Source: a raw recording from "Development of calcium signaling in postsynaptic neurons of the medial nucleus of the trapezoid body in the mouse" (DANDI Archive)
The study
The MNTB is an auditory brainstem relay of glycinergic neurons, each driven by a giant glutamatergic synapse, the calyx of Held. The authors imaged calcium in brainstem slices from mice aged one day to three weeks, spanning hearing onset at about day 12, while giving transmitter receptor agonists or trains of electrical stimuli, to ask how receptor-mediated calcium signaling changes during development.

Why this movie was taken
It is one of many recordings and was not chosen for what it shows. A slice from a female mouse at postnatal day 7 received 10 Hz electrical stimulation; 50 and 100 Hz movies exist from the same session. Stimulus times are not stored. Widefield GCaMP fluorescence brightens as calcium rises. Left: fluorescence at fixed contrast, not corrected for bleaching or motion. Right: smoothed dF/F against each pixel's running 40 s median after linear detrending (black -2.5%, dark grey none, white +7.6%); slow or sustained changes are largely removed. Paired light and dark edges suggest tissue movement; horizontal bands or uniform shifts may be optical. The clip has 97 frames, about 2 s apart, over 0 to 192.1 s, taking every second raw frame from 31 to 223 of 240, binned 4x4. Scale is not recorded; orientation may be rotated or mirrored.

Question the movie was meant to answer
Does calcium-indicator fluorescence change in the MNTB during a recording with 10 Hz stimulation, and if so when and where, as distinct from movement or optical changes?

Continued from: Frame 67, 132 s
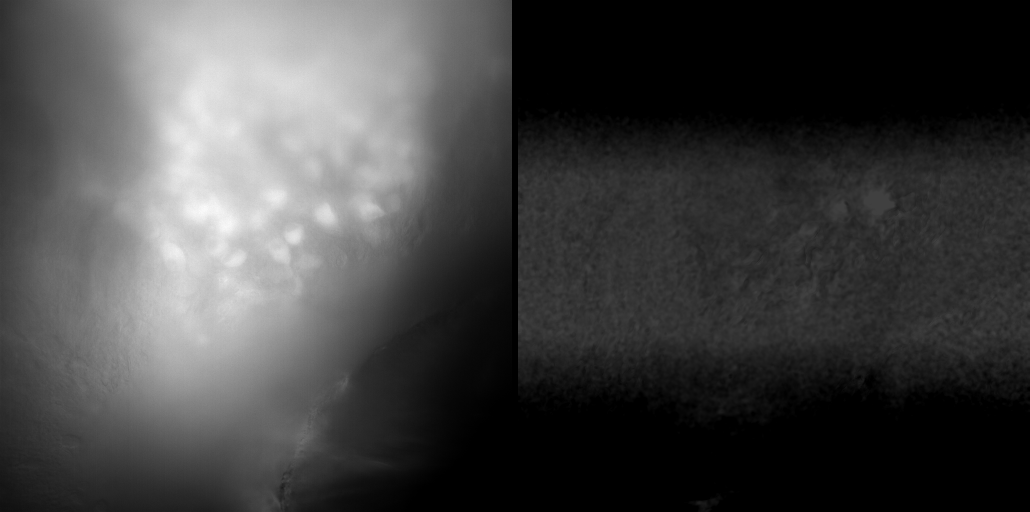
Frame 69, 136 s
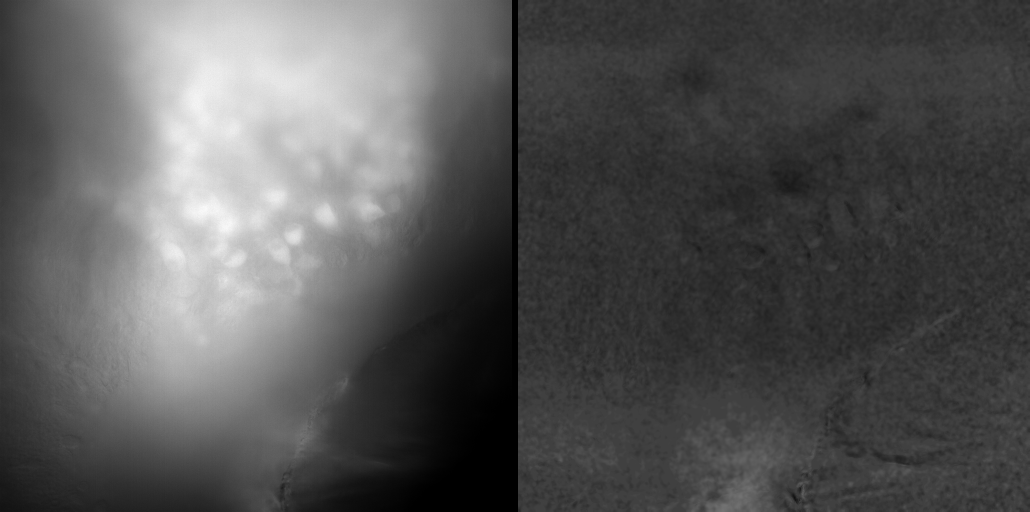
The two MNTB neurons at the cluster's edge keep losing fluorescence slowly; they do not rise here. Their patches stay slightly lighter than nearby tissue at 134 s because the surrounding tissue has dimmed and their medians are still falling. Against their neighbours both cells decline without a bump through 136 s, as slow calcium clearance or bleaching would allow. Thin movement edges then mark somata in the same area. No shared response to the train appears.

Elsewhere, a few soma-sized areas among the blurred neurons darken from faint at 134 s to distinct at 136 s. The cells there do not fall against their neighbours when displacement is allowed for, while the sharp line and the streaks beyond it regain paired edges, so movement or defocus is the better explanation. One blurred cell on the side nearer the sharp line is instead starting a weak rise.

The glow near the line's lower end outlasts the fault. Its contraction toward the line's base in dF/F hides a broader remainder, still 5 to 7% above its level before 88 s.

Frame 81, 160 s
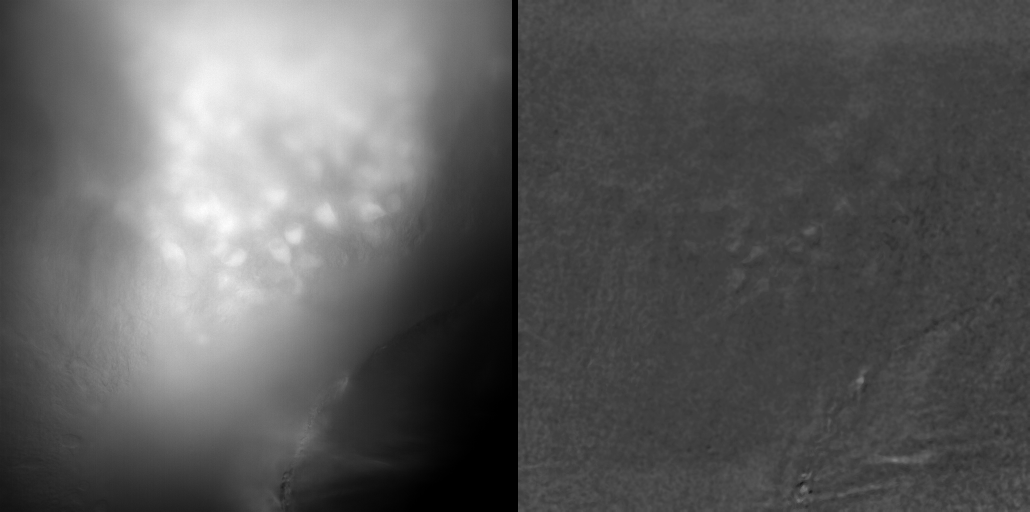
The MNTB slice shifts, and several focused somata only appear to brighten together. From 144 to 148 s light-and-dark relief marks somata, the sharp line and the streaks beyond it, and by 152 s the soma edges have changed orientation, as the tissue jumps back by a small fraction of a soma width. About five small light patches then appear by 156 s over neighbouring focused somata and are still there at 160 s. They largely disappear when the displacement is allowed for, so they show position rather than calcium entry; the spot that stays light on the sharp line's bend fits this too.

One blurred neuron on the side nearer the sharp line does rise on its own, gaining about 1.5% against its neighbours between 134 and 160 s. That is probably slow calcium entry, with no link to the other cells or to a train.

The glow near the line's lower end seems gone by 140 s in dF/F, but the tissue there remains about 5 to 6% brighter than before 88 s. The running median now takes that level as normal. Such persistence could mean incompletely cleared calcium or a lasting optical change.

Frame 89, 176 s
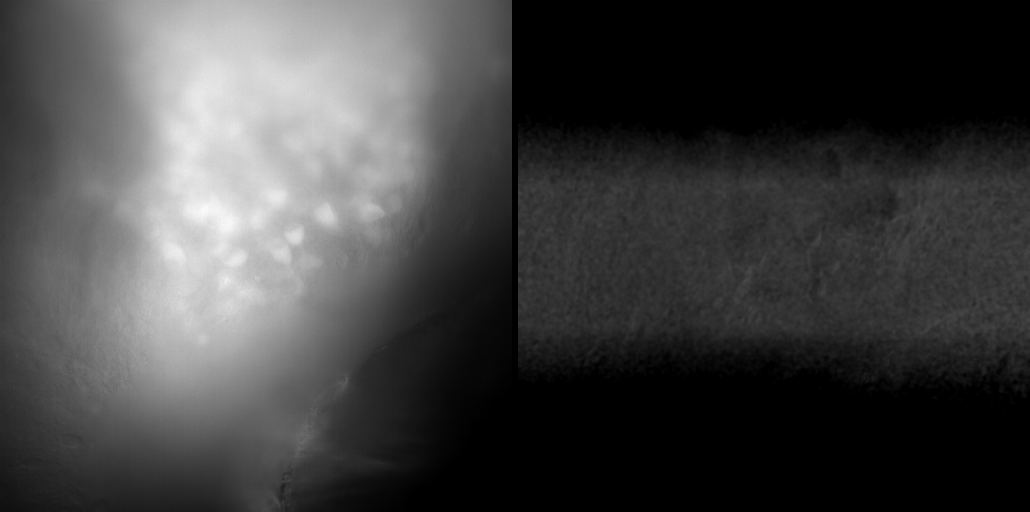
The MNTB neurons show only slow, separate changes in this interval. The small light patches on focused somata gain dark flanks by 162 s, give way to slanted relief by 168 s and are nearly gone by 170 s, as a shifting slice would produce.

Among the blurred neurons, a rounded light patch stands out at 168 to 170 s without paired edges. Allowing for displacement, that cell has gained under 1% against its neighbours since about 150 s and does not lose it by 174 s, so its fading in dF/F is partly the running median and the dimming tissue. A weak calcium rise or a focus change could do this.

At the cluster's edge facing the sharp line's upper end, an area overlapping a focused soma darkens, faintly at 170 s and clearly by 174 s, and it persists in the spared middle at 176 s, so the exposure fault did not create it. It covers the neuron that rose most before 90 s and has been losing fluorescence since. Continuing recovery of calcium, or bleaching, fits that history; focus may add to it. No shared rise marks the train.

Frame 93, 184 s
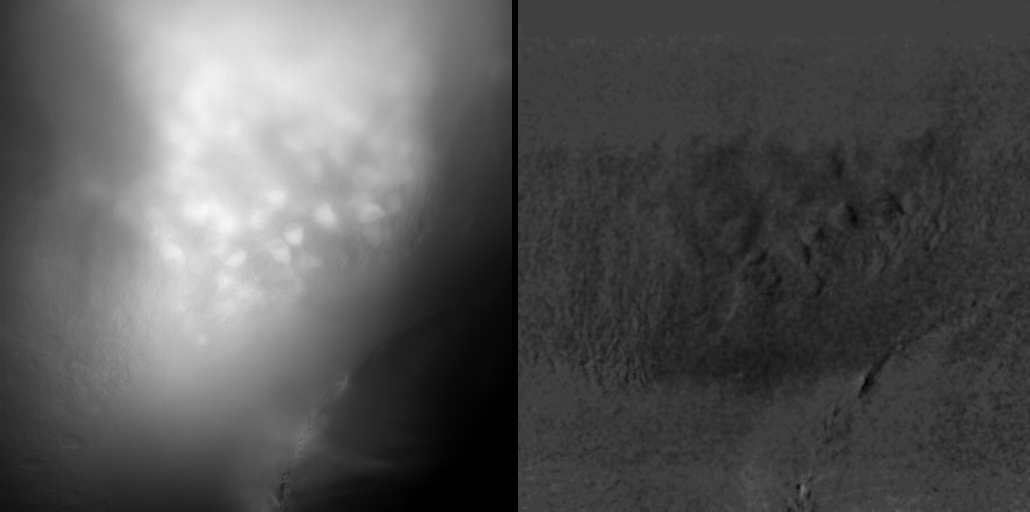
The MNTB neurons show no new whole-cell calcium rise after the exposure fault clears at 178 s; instead, the tissue shifts again. The dark area over a focused soma at the edge facing the sharp line's upper end persists through 182 s, but by 184 s dark slivers along the edges of several neighbouring somata overlay it. That neuron has been losing fluorescence since its rise before 90 s, so slow calcium recovery or bleaching explains part of the darkening and displacement explains the slivers. The sharp line also darkens progressively from 178 s, with light edging.

By 184 s, dF/F is mildly low across much of the cluster and the adjoining fibre tissue. Slow calcium clearance could contribute in individual cells, but no shared rise preceded it in this interval, and the low zone has a straight upper border that cuts across cells, so an optical change fits better. The margins' almost noise-free grey probably reflects a median distorted by the repeated faults, so it does not show that cells there are quiet. Nothing marks the train.

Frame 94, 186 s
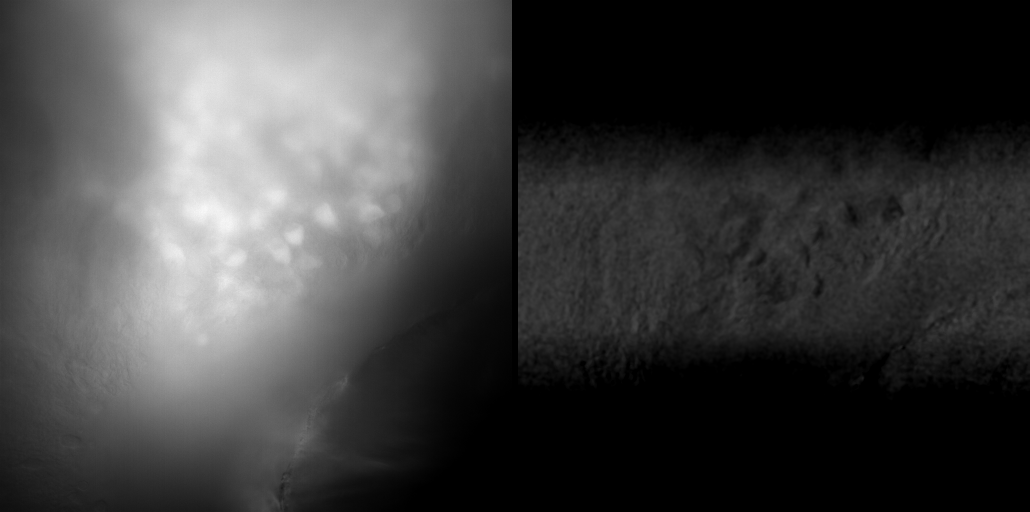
The MNTB neurons show no calcium rise at 186 s, and the sudden loss along both margins is the exposure fault again: it cuts straight across cells, fibres and dim tissue within one frame step, and raw fluorescence dims there too. Any response in the hidden cells would be missed.

In the spared middle, the mild dF/F deficit over the cluster becomes more even with the fibre tissue beside it. Because this deficit eases within one step without any soma brightening as a whole, it supports an optical change over the slow calcium clearance I left possible at 184 s.

Dark slivers stay on several focused somata, including those facing the sharp line's upper end, while some of their light partners soften. Lasting displacement with a slight focus change probably explains this. A small, roughly soma-sized dark area low in the cluster also persists; lower calcium there is possible, but the slivers around it favour movement. Nothing marks the train.

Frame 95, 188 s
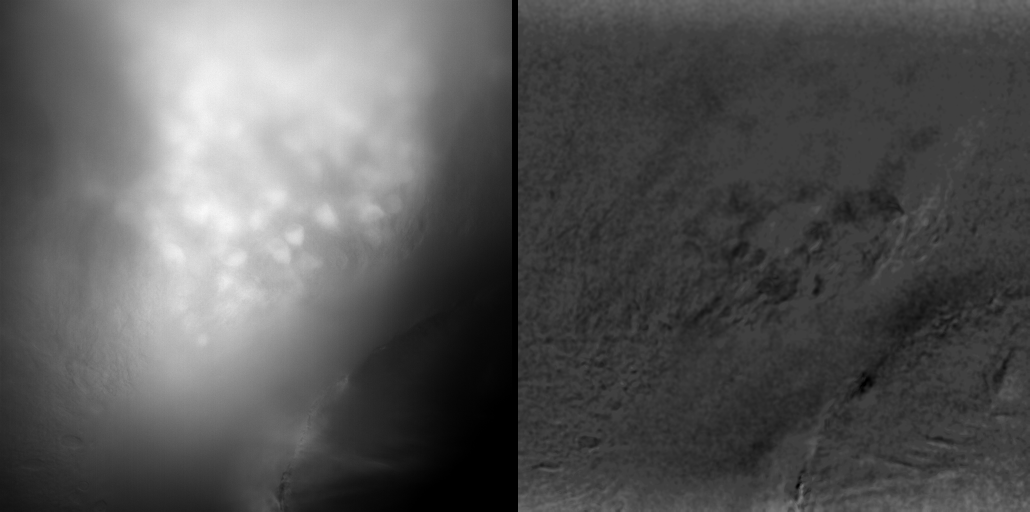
Several focused MNTB somata stay below their own baseline at 188 s while the tissue between them recovers as the exposure fault clears. The deficit now spans whole soma widths at the edge facing the sharp line's upper end and low in the cluster, with a fainter extension into the blurred neurons. A simple sideways shift no longer explains all of the darkening that I described as slivers at 184 and 186 s.

For the edge neuron, slowly falling calcium after its earlier rise probably contributes. Many other bright somata have lost a little contrast since about 168 s with no preceding rise, while dim cells between and below them gain it. Opposite changes in neighbouring cells at the same time fit a slow focus change better than calcium falling everywhere. The fibres beside the cluster also gain light streaks as the sharp line brightens along its lower part and darkens at its bend. A diffuse dark band alongside the line resolves into no cells, so it is probably movement or optical too.

No soma rises abruptly, and nothing marks the train. The flat grey between cells may be the running median matching the current value, not proof of quiet.

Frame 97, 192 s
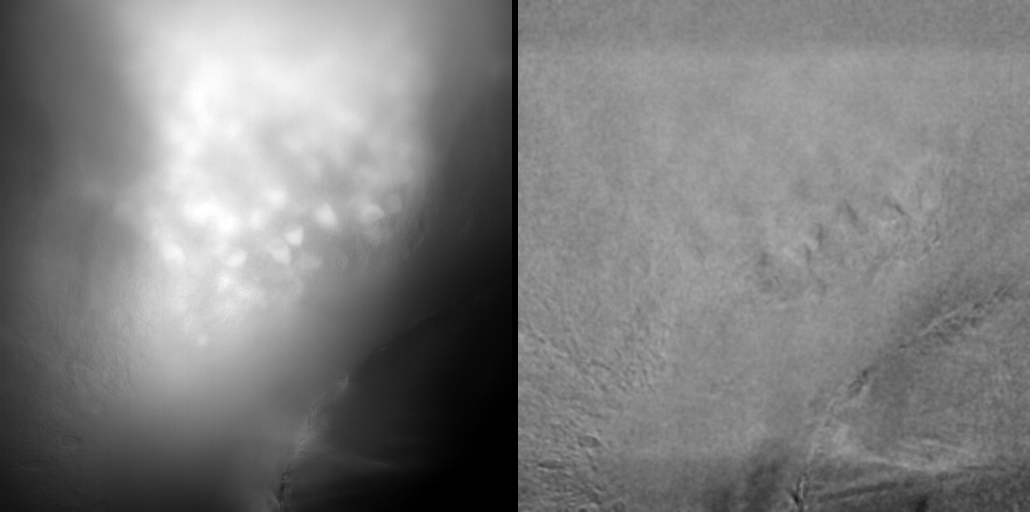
The MNTB neurons brighten at the end of the clip, but so does nearly everything else. dF/F climbs over two frame steps to roughly 3% above baseline, in the cluster, fibres and much of the dim tissue, and straight-edged margins lag behind. The rise scales closely with each area's own brightness, as extra illumination or detection would make it, whereas calcium entering through calyx-driven synapses should make responding somata or neuropil stand out. A further response to the train is therefore unlikely, although a small one could be hidden within it.

The whole-soma deficits I stressed at 188 s did not last: by 190 s they shrink to a few patches, and by 192 s mostly to slivers at soma edges with a faint dark area low in the cluster. The sharp line and nearby streaks change contrast too, favouring displacement or defocus.

The clip thus ends without a new soma-confined response. Several neurons that rose earlier are still slightly brighter than their neighbours, so their calcium may not have fully recovered; stable focus would be needed to be sure.

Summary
At postnatal day 7, MNTB principal neurons are driven mainly by a calyx of Held. Glutamate released there depolarizes the cell, and calcium can enter through voltage-gated channels and glutamate receptors before pumps and buffers clear it. Two kinds of signal survive allowance for displacement. First, individual somata brighten slowly at different times: one at the cluster's edge from 0 to 26 s, several nearer the sharp line from about 45 to 75 s, and the strongest, gaining roughly 8% against its neighbours, by 90 s. Most then fade slowly. Second, from 92 to 96 s the cluster rises 2 to 3%, the dim tissue beside it about 4%, and a round zone near the sharp line's lower end about 25%. The dim tissue falls back by 98 s; the round zone decays steadily, to 13% at 120 s and about 6% after 140 s. A few cells start lasting rises with it.

The slice moved repeatedly and focus probably drifted. Losses along straight-edged margins from 6 to 28 s and again from 64 s, and the brightening at 192 s, are optical or readout effects.

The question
Yes, fluorescence changes in and beside the MNTB. The best candidate for a response to the 10 Hz train is the rise at 92 to 96 s: two other day-7 recordings with stimulation show a similar surge at 92 to 102 s, and unlike the 192 s step it does not scale with tissue brightness. Stimulus times are not stored, so this is an inference. Most bright somata rise no more than the surrounding glow, so the signal cannot be assigned to focused neurons. The slow single-cell rises are staggered and mostly precede it. Paired edges at 0 s and the somatic patches at 160 s are movement; the bands at 124 s are the fault. The running median hides sustained changes, including most of the round zone's decay.

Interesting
1. Single neurons brighten over 10 to 30 s and recover over a minute or more, each on its own schedule. Spontaneous activity could do this, but so could injury: calcium-loaded neurons collect near the surface of neonatal slices and fail to join evoked activity (PMC11232372). Confidence that these are calcium rises is moderate to high; in their cause, low. Imaging without stimulation, with a death marker and then receptor or channel blockers, would separate them.

2. The round zone near the sharp line rises within 4 s and has not returned to its earlier level 100 s later. Sustained calcium in fibres or glia close to the stimulating electrode is possible; scattered light from a shifted object is the rival. Confidence is low to moderate. Moving the electrode, or blocking axonal spikes while imaging a glial marker, would test this.

3. Some somata low in the cluster gain contrast through the clip while bright ones lose it. Focus drift or slow swelling is moderately likely, slow calcium loading of some neurons less so. Repeated z-stacks with a reference dye, analysed against a fixed baseline, would distinguish them.

